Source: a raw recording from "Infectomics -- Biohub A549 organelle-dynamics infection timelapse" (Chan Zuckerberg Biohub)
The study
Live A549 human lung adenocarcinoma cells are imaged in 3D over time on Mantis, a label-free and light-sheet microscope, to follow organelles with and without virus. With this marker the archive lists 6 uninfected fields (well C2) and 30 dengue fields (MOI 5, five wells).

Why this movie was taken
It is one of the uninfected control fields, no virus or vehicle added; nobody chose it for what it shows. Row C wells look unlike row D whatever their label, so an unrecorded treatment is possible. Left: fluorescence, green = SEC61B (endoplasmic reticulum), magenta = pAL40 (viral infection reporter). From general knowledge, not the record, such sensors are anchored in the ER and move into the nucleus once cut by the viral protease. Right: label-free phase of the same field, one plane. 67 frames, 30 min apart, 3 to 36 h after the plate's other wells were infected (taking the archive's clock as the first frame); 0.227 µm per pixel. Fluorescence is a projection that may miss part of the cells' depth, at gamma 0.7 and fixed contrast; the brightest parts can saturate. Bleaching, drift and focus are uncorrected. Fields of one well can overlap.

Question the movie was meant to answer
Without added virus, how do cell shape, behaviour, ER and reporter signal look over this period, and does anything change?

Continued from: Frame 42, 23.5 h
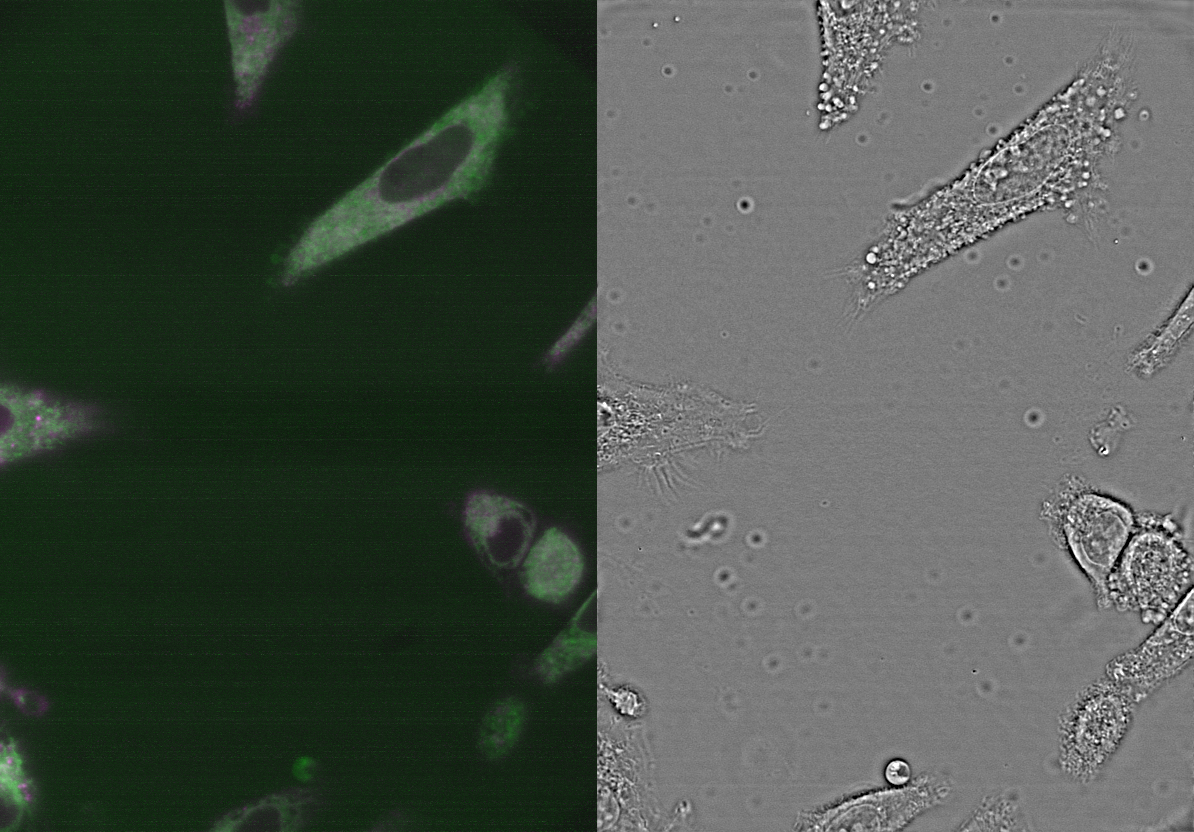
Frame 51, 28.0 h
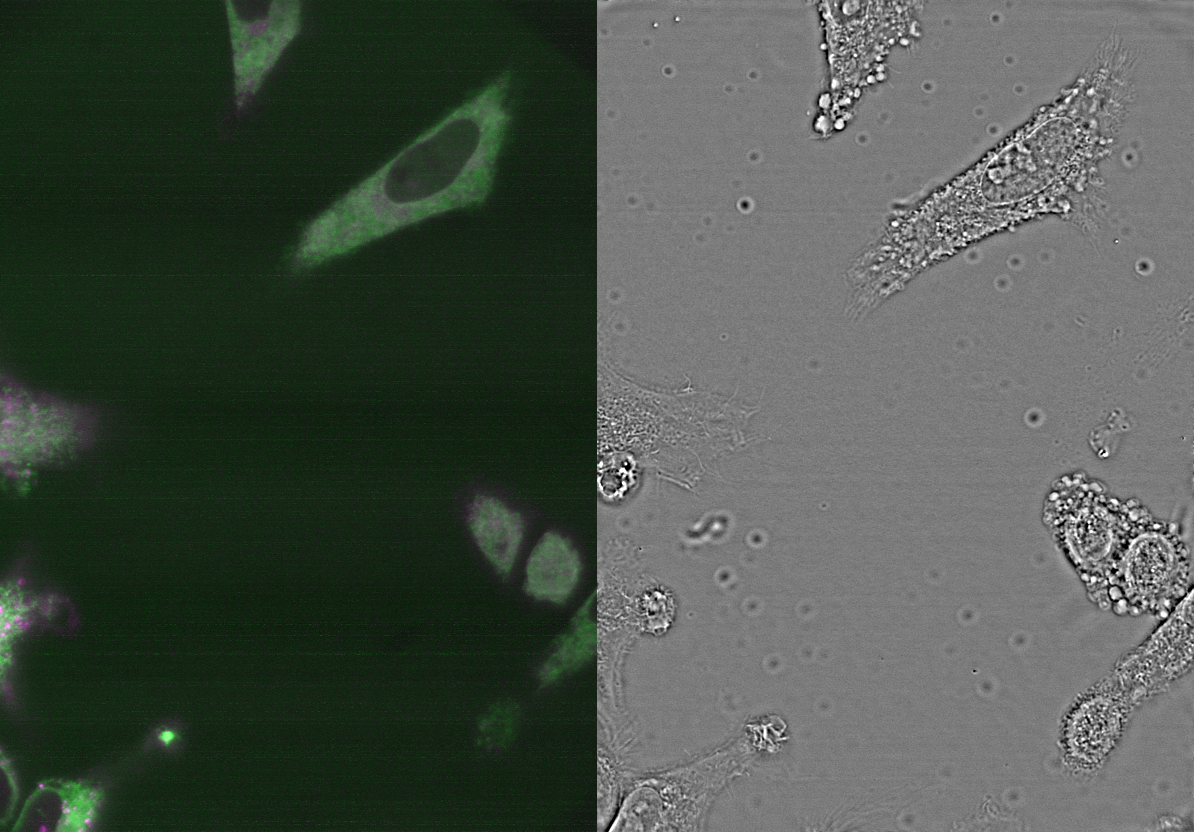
The compact cell's daughters are failing to spread. The upper one had drawn in its free edge by 24.0 h, and both have stayed domed and fringed with rounded blebs or vesicles for hours, longer than mitotic exit would explain; poor adhesion or stress is likely. Nuclear outlines are visible in both by phase, so the upper nucleus's lost SEC61B void is probably a depth effect. The neighbour's lower daughter has not spread either, and its SEC61B signal has fallen by more than half since 19 h while the compact cell's lower daughter has kept its own. Loss of ER or of the reporter protein in that cell is therefore likely, beyond bleaching.

Elsewhere cells probe more than they travel. The reporter-rich cell repeatedly pushed out and withdrew thin SEC61B-poor tips while its nucleus left the field. A granular round body carrying SEC61B and reporter puncta lies at its margin, probably a remnant of a cell that died out of view. Below it, short knobbed processes came and went; ER filled their base from 25.5 h. Another cell extended its process about 27 µm after 27.0 h, with a compact SEC61B spot at the tip, either condensed ER or attached debris.

The spindle cell's ER drew back about 4–5 µm from the narrow end, leaving fibrous membrane attached. Visible nuclei show no clear reporter gain.

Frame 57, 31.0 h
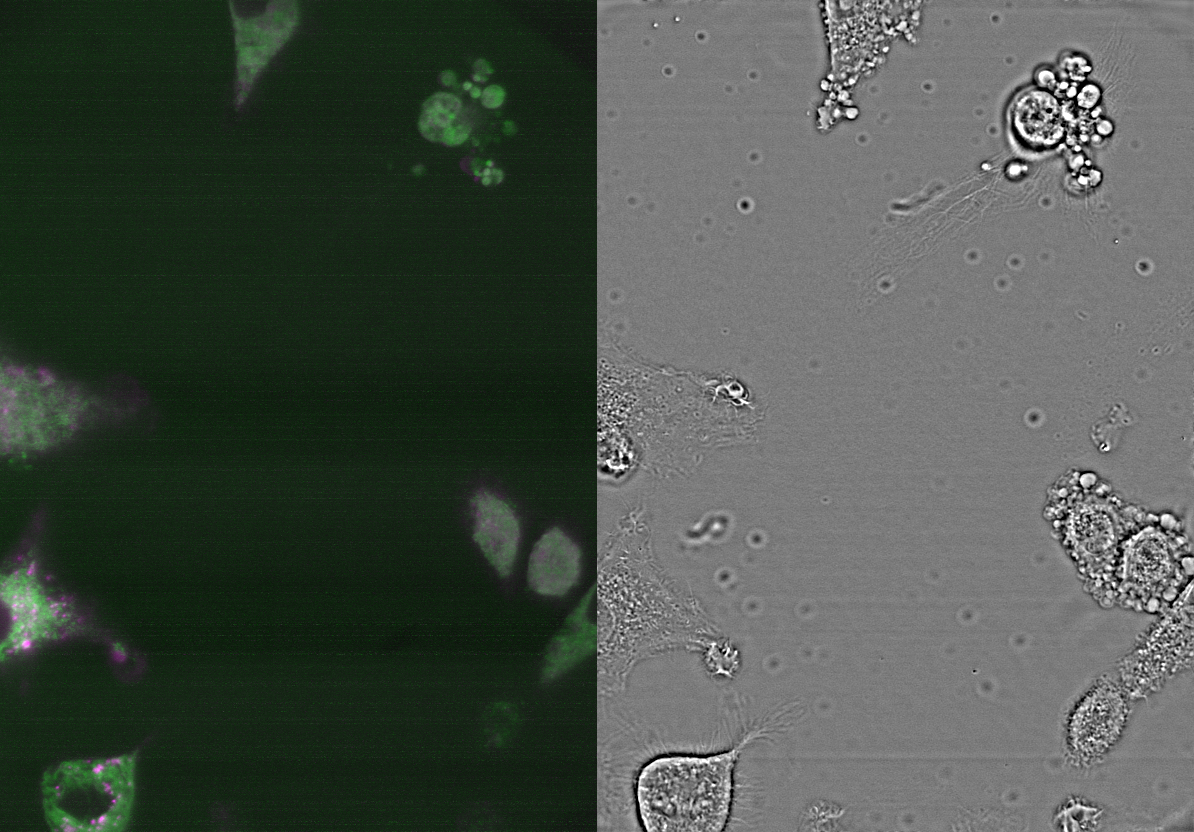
The spindle cell has died, most likely by apoptosis. Flat and adherent through 30.0 h, it collapsed within half an hour into a blebbing mass, then by 31.0 h broke into a round body a little over 10 µm wide and a cluster of vesicles, leaving its retraction fibres behind. SEC61B persists in the fragments, so ER membrane was packaged into them, probably by actomyosin-driven blebbing. Separated bodies argue against mitotic blebbing, and its nucleus showed no reporter rise beforehand. The cause is unknown.

The cell at the lower edge moved further into view, then rounded after 30.5 h, probably entering mitosis: its oval nucleus became a smaller, irregular gap amid retraction fibres. A bright reporter spot kept its place inside that nuclear outline, beside the nucleolus-like bodies, through 30.5 h. Once the cell rounded, equally bright puncta lay at the edge of the gap, so the spot may have been displaced and not dissolved; a nuclear body or a vesicle in a nuclear fold are both possible. Its bright SEC61B tip had dispersed by 28.5 h, favouring condensed ER over debris.

The compact cell's daughters remain domed and blebbed.

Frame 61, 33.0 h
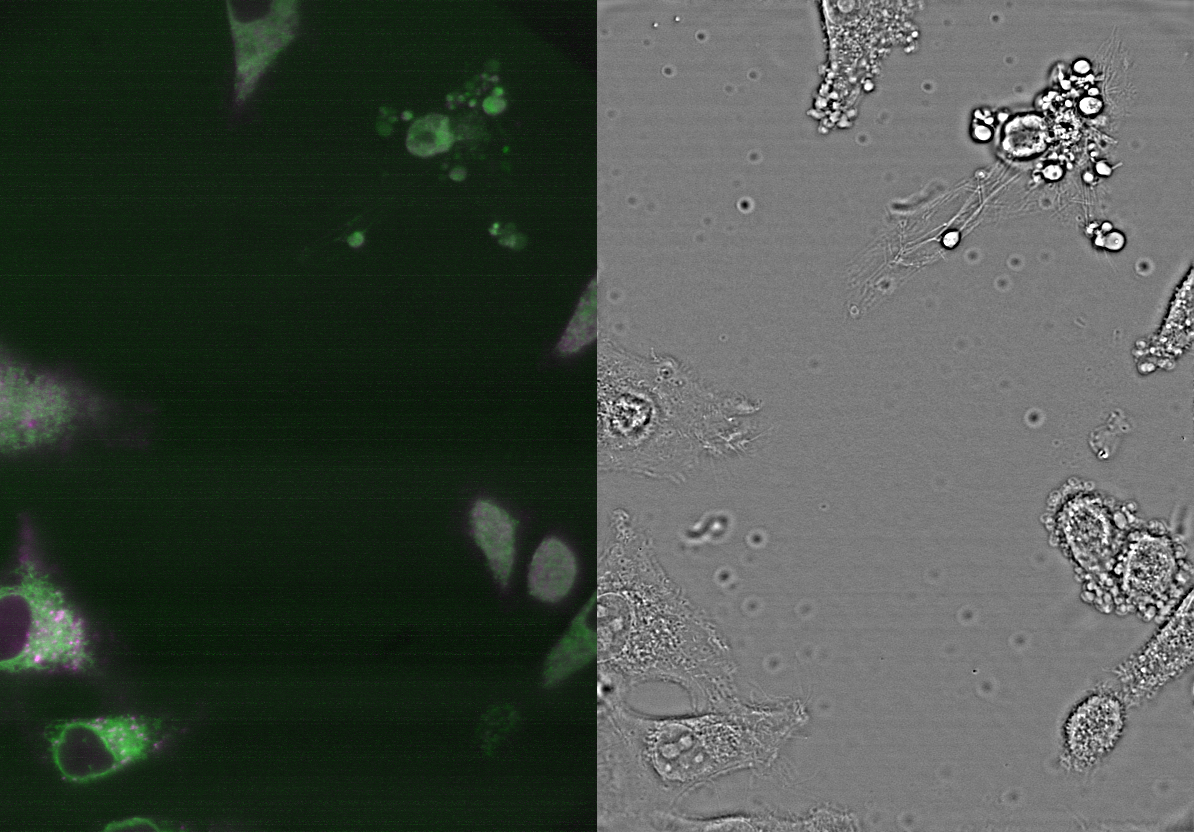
The rounded cell at the lower edge has divided, confirming mitosis. By 31.5 h two flattening daughters were joined by a thin thread, probably the intercellular bridge, and SEC61B already outlined a re-formed envelope in both. The upper daughter's nucleus then doubled in area and rounded to about 11–12 µm, as expected when a nucleus decondenses and imports protein, while ER and reporter puncta gathered on one side, toward its ruffling end. Phase shows nucleolus-like bodies with no matching bright reporter spot, so a nucleolar origin for the mother's spot looks unlikely.

The cell above brought its nucleus into view and repeatedly extended and withdrew reporter-bearing, SEC61B-poor protrusions; its nuclear haze is a little under half its cytoplasm.

The dead spindle cell keeps breaking up: its main body shrank slightly and SEC61B-bearing vesicles moved 10–20 µm away by 32.0 h. One now lies on the old retraction fibres, joined to the main body by thin SEC61B-positive strands, so drawn-out membrane, and not only free drift, links the fragments. A blebbing cell enters from the side. The compact cell's daughters remain domed.

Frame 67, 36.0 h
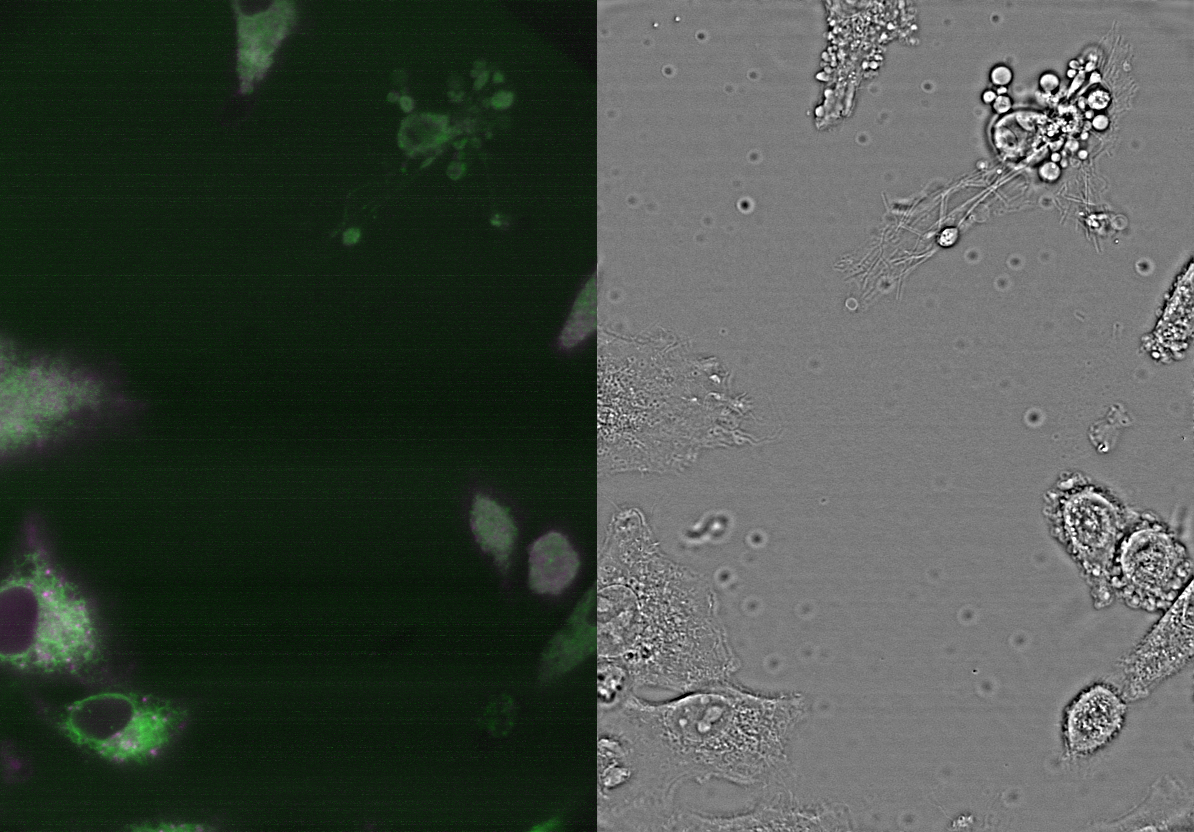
The lower-edge daughter is settling into interphase and moving toward the cell above. Its nucleus shifted about 9 µm, mostly before 35.0 h, and became oval, while the dense ER swung from beside it to below it. The gap between the cells narrowed, but contact hasn't stopped either one ruffling. The nucleolus-like bodies went from several round profiles to two elongated ones, perhaps by coalescence, as in early G1, although nuclear rotation or focus could mimic this.

The dead spindle cell is probably progressing to secondary necrosis: one bright fragment cluster swelled by 33.5 h and collapsed into SEC61B-poor debris by 34.0 h, and the main body later turned paler. No cell visibly engulfs it.

The compact cell's daughters stay domed, with a thinner bleb fringe. The neighbour's lower daughter, unspread since its birth, has lost nearly all its SEC61B signal and is probably degenerating. Without added virus, ER networks persist through migration and reform after division, with one death followed directly. Nuclear haze in the cell above stays at roughly half its cytoplasm, with no clear reporter translocation.

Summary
In these sparsely plated A549 cells, thin ruffles extend first and SEC61B-marked ER follows, while the nucleus moves between competing adhesions. Early on, cells crawled, turned and retracted. The reporter-rich cell swapped fronts at 6.5–7.0 h, and touching cells parted by 10.5 h. Four divisions were inferred: the compact cell's neighbour (10.5–11.0 h), the lower cell (11.0–12.0 h), the compact cell (17.0–18.0 h) and a lower-edge cell (31.0–31.5 h). Each began with rounding on retraction fibres; a cell at the lower side edge (19.5–20.5 h) and perhaps the top cell (14.5 h) did the same partly out of view. ER-lined nuclei re-formed within about an hour in both daughters of the lower and lower-edge cells, and in the upper daughters of the other two. Recovery differed: a lower-edge daughter spread within about two hours, whereas the compact cell's daughters stayed domed from about 24 h and the neighbour's lower daughter never spread, losing about 90% of its SEC61B signal between 12 and 36 h. The spindle cell, almost stationary from 7 h, collapsed at 30.5 h and broke into ER-bearing vesicles, probably by apoptosis and later secondary necrosis. Reporter dimmed in long-resident cells without accumulating in nuclei.

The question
Largely answered for the reporter, partly for the rest. Uninfected cells change considerably: they migrate (3.0–10.5 h), divide (10.5–12.0, 17.0–18.0 and 31.0–31.5 h), and one dies (30.5–36.0 h). ER follows cell shape and remains reticular in well-spread cells (36.0 h). The reporter stays mainly cytoplasmic: nuclei hold about 0.4–0.8 of the cytoplasmic level, reaching parity in one dim new daughter, and absolute nuclear signal falls. The ratio rose in the reporter-rich cell (0.45 to 0.8, 12–19 h) only because its cytoplasm faded faster. In a dengue field from well D3, by contrast, most nuclei exceed cytoplasm two- to six-fold by 11 h and often more than five-fold by 15–19 h, as reported for an ER-anchored dengue reporter that did not translocate in mock cells [PMC9640912]. Rounding, blebbing and death are therefore not specific to infection, whereas strong nuclear accumulation was not seen here. Falling signal may reflect bleaching, focus or expression, and dim domed cells hide their nuclei. One field, compared across rows that differ and with a possible unrecorded treatment, cannot set baseline rates.

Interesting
1. Long-resident cells dim, and the spindle and top cells gain granules (3.0, 10.5, 23.5 h), whereas later arrivals are brighter (28–36 h); the spindle cell lost about three quarters of its reporter and nearly two thirds of its SEC61B by 28 h. This could reflect cumulative light exposure, with stress contributing to poor spreading and death. The dimming difference is clear, the cause uncertain. Test: compare unexposed fields and reduced light doses, with lipid-droplet and caspase dyes.

2. Fresh protrusions contain reporter but little SEC61B (6.5, 7.0, 36.0 h), and nuclei contain some reporter where SEC61B is nearly absent (9.0, 19.0 h). Some reporter is probably not ER-bound, though thin peripheral ER may be too faint to detect. The pattern recurs; its meaning is uncertain. Test: co-image cytosolic, membrane and second ER markers, and use uncleavable and cleaved reporter controls.

3. The compact cell, with two nuclear profiles (3.0–15.0 h), divided into daughters that stayed domed and blebbed, and the lower one again showed two profiles (20.0–20.5 h). Abnormal nuclear shape or ploidy could impair recovery. Against that, the neighbour had one nuclear profile and its lower daughter also failed to spread, so the link is speculative. Test: track DNA and lamin in 3D through division, and compare respreading of daughters from mothers with single and divided nuclei.

